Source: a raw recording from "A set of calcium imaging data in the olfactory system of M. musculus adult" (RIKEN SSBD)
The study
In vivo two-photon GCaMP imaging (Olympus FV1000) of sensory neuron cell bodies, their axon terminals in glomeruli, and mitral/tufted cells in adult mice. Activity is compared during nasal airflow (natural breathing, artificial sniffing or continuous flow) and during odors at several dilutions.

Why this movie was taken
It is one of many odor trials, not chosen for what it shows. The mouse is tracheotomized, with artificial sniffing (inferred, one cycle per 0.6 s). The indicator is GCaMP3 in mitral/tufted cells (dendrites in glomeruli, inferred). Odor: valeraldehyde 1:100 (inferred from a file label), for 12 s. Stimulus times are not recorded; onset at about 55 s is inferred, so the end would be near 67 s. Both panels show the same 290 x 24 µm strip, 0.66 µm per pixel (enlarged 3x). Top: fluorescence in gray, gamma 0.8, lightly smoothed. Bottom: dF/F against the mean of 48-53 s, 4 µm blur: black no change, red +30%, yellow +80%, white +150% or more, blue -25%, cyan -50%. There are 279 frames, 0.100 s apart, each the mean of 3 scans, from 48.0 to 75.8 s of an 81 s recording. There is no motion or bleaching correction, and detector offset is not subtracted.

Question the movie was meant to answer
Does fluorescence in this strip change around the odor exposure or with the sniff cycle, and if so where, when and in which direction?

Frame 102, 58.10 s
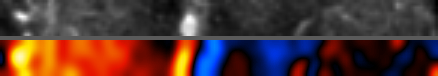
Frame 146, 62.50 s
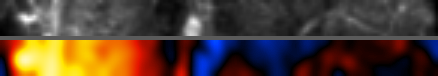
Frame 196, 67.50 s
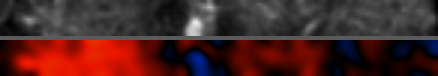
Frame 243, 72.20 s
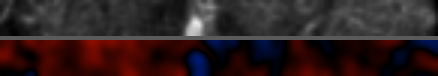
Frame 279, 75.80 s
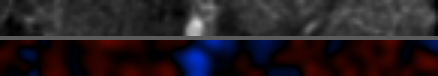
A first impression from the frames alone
The first territory's response changes place at odor end: outer processes drop out while inner neuropil carries the tail. Seen: during odor the compact outer process and the straight process beside it are the strongest part of the territory, still near 100% or more at 67.00 s. At 67.50 s they lose that lead. At 67.80 s the inner neuropil is up about 40% while the outermost process is only slightly raised and the straight process is no longer distinct. Later weak rises (70.20, 71.00, 72.20, 72.60 s) are centred on the inner neuropil. The reverse holds at onset: at 55.20 s the outer part rises most. The notes treat this area as one territory. Inference: it may hold two glomeruli, or two sets of dendrites (for example mitral and tufted, or shafts and tuft branches), with one following odor tightly and the other driven by airflow or residual odor. Rivals: faster calcium clearance in outer processes, or those processes leaving focus. The second is weaker at 67.50 s, when the body hardly moves sideways, but strong after 68.1 s, when tissue shifts 2-3 µm.

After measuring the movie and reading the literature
After odor ends, bright fibers fall silent first
In four of four trials in one mouse, when the odor was switched off a patch of smell-brain tissue kept flashing weakly with the next few sniffs, while the bright fibers at its outer edge, which had flashed most strongly during the odor, fell almost silent.

What cannot be tested comes first: these files carry no cell labels, depth stack, air-only trial or second odor. The cells, the glomerular border and the cause are therefore open.

A mouse breathing by artificial sniffs smells valeraldehyde for 12 s, and a patch of mitral/tufted dendrites lights up with every sniff. The first reader noticed that at odor end the bright outer processes lose their lead and duller inner neuropil carries what remains. That is there in 4 of 4 trials of this strip, weakest in _26. In the main movie the compact outer process falls from 2.16 to 0.41 dF/F by about 67.9 s while inner neuropil goes from 1.48 to 1.02.

This is not slow decay: the neuropil rises again on following sniffs. With calcium decay removed, the first post-odor bin has 37-84% of odor drive in the neuropil and 2-15% in the compact process. The tail is not a dimmer odor map: they correlate at -0.25 to 0.30, although dim odor troughs match the odor map at 0.99. Bright and dark pixels chosen from the other three trials give the same answer, the difference falling from about 0.2 to about zero in 4 of 4. Averaging of scans and smoothing would blur such a split, not make it.

Two tests narrow the causes. In _30 the first tail cycle drives the neuropil as much as the weakest odor cycle, yet the compact process gets 0.15 rather than 1.00, which argues against a simple threshold. And the neuropil's peak moves 0.12-0.17 s earlier in the sniff (or about 0.45 s later) in 4 of 4, with odor windows scattering by only 0.02 s, while the middle territory's sniff phase stays put. The tail's drive differs in timing, not just strength.

How the two signals are arranged is less certain. Neuropil on both sides of the straight process has a tail, while the process adds none in 4 of 4. That favors different cells mixed in one glomerulus. Against it, bright and dark pixels inside the inner territory differ only slightly, and the compact process's contrast ends slightly below baseline, so some drift exists. Two overlapping glomeruli remain nearly as likely.

The reader's reversal at onset fails: onset is the ordinary odor pattern.

The source paper could not be found. The nearest paper opened, PMC6597857, shows that sister tufted cells of one glomerulus differ in timing; OFF responses are known in juxtaglomerular cells (PMC3578271). What remains new is the split at odor end between bright processes and neighboring neuropil. It is a new case of a known kind, in one strip. A depth stack tracing the processes, lower odor dilutions and an air-only switch would settle it.

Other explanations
1. Two adjacent or partly overlapping glomeruli, about 35%. For: ratio steps near 65 px and the inner territory is nearly uniform. Against: neuropil among the outer processes keeps a tail (gap tail/odor 0.26-0.49 versus 0.06-0.19 in the compact process), though blur or overlap in depth could do this. Not excluded.
2. One shared input with a high threshold or steep nonlinearity in bright processes, about 10%. Across 19-20 odor cycles per trial the compact process is a sublinear follower of the inner drive (slope 0.46-0.87); in _30 the first tail cycle (inner 0.84) overlaps the weakest odor cycle (inner 0.82, compact process 1.00), yet the compact process gets 0.15. The needed power would be 2.3-11 depending on trial (tau 0.3). For: only _30 overlaps in level; in main, _26 and _28 tail drive lies below the odor range.
3. Faster calcium clearance in outer processes, under 3%: the inner neuropil re-rises.
4. Movement or defocus, about 5%. For: main shifts several px after 68 s, and the compact process's raw contrast is below baseline in the tail in 4 of 4 trials (0.070 to 0.041, 0.025 to 0.014, 0.053 to 0.045, 0.055 to 0.036), with only partial recovery in three of them after 72 s, so slight drift exists. Against: _30 and _28 hardly move and a +-6 px search does not restore the contrast; the straight process's raw contrast is back at baseline, not gone.
5. Display, saturation or splicing, under 1%.

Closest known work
Nearest: PMC6597857 (opened, passages). Artificial inhalation and two-photon GCaMP6f; sister superficial tufted cells of one glomerulus differ in latency and time to peak from each other and from the glomerular signal. Same: diversity within a glomerulus under artificial inhalation. Differs: single-inhalation dynamics of somata. Left as new here: the split at odor end between bright processes and adjacent neuropil.
PMC5890244 (opened, passages): sister M72 mitral/tufted cells respond diversely. Differs: spikes, first sniff after onset.
PMC8059884 (opened, passages): glutamate on mitral/tufted tufts returns fast or slowly after odor end. Differs: compared between glomeruli and odorants.
PMC3578271 (opened, passages): ON and OFF juxtaglomerular neurons. Differs: somata, synthetic dyes.
PMC6397952 (opened, passages): mitral/tufted cells selective for concentration increments or decrements. Differs: spikes, no glomerular location.
PMC6265328 (opened, passages): functional microdomains from mixed sensory input, 4.8% of glomeruli in OMP+/- mice. Differs: sensory terminals, odor tuning.
PMC6175855, PMC7782477: abstracts only.

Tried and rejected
- Display-color values: replaced by gamma-inverted gray because color saturates.
- Right-half registration for the left half: halves shift differently, so a left-half odor template was used. Template bias checked by a +-6 px search and regions chosen from other trials.
- Scaled-copy hypothesis: rejected. Single faster decay constant: rejected. Static threshold: disfavored. Altered sniff clock: rejected. Onset as mirror image: rejected.
- My own earlier claim that a bright process inside the inner territory (71-76 px) joins the split: weakened. Its excess in tail is 0.023, 0.042, 0.024, 0.000 against 0.128, 0.113, 0.153, 0.095 in odor, its raw contrast drifts (_30: 0.015 before, 0.040 after 72 s), and the cross-validated inner-only test is weak.
- Measured but against: the straight process's excess in main reappears weakly in one bin (0.23 of odor drive from 68.7 s, se 0.10). In _26 the compact process keeps a tail close to the inner one (0.44 versus 0.57 dF/F), but relative to odor it is lower (0.10 versus 0.37 drive).
- A first sniff-rise run crashed and was repeated.
- Processing: each frame averages 3 scans over 0.1 s and is lightly smoothed. This blurs processes into neuropil, lessening the contrast, and cannot create a re-rise on later sniffs or a repeated phase shift. The excerpt begins at 48 s and ends at 75.8 s; the finding lies well inside.

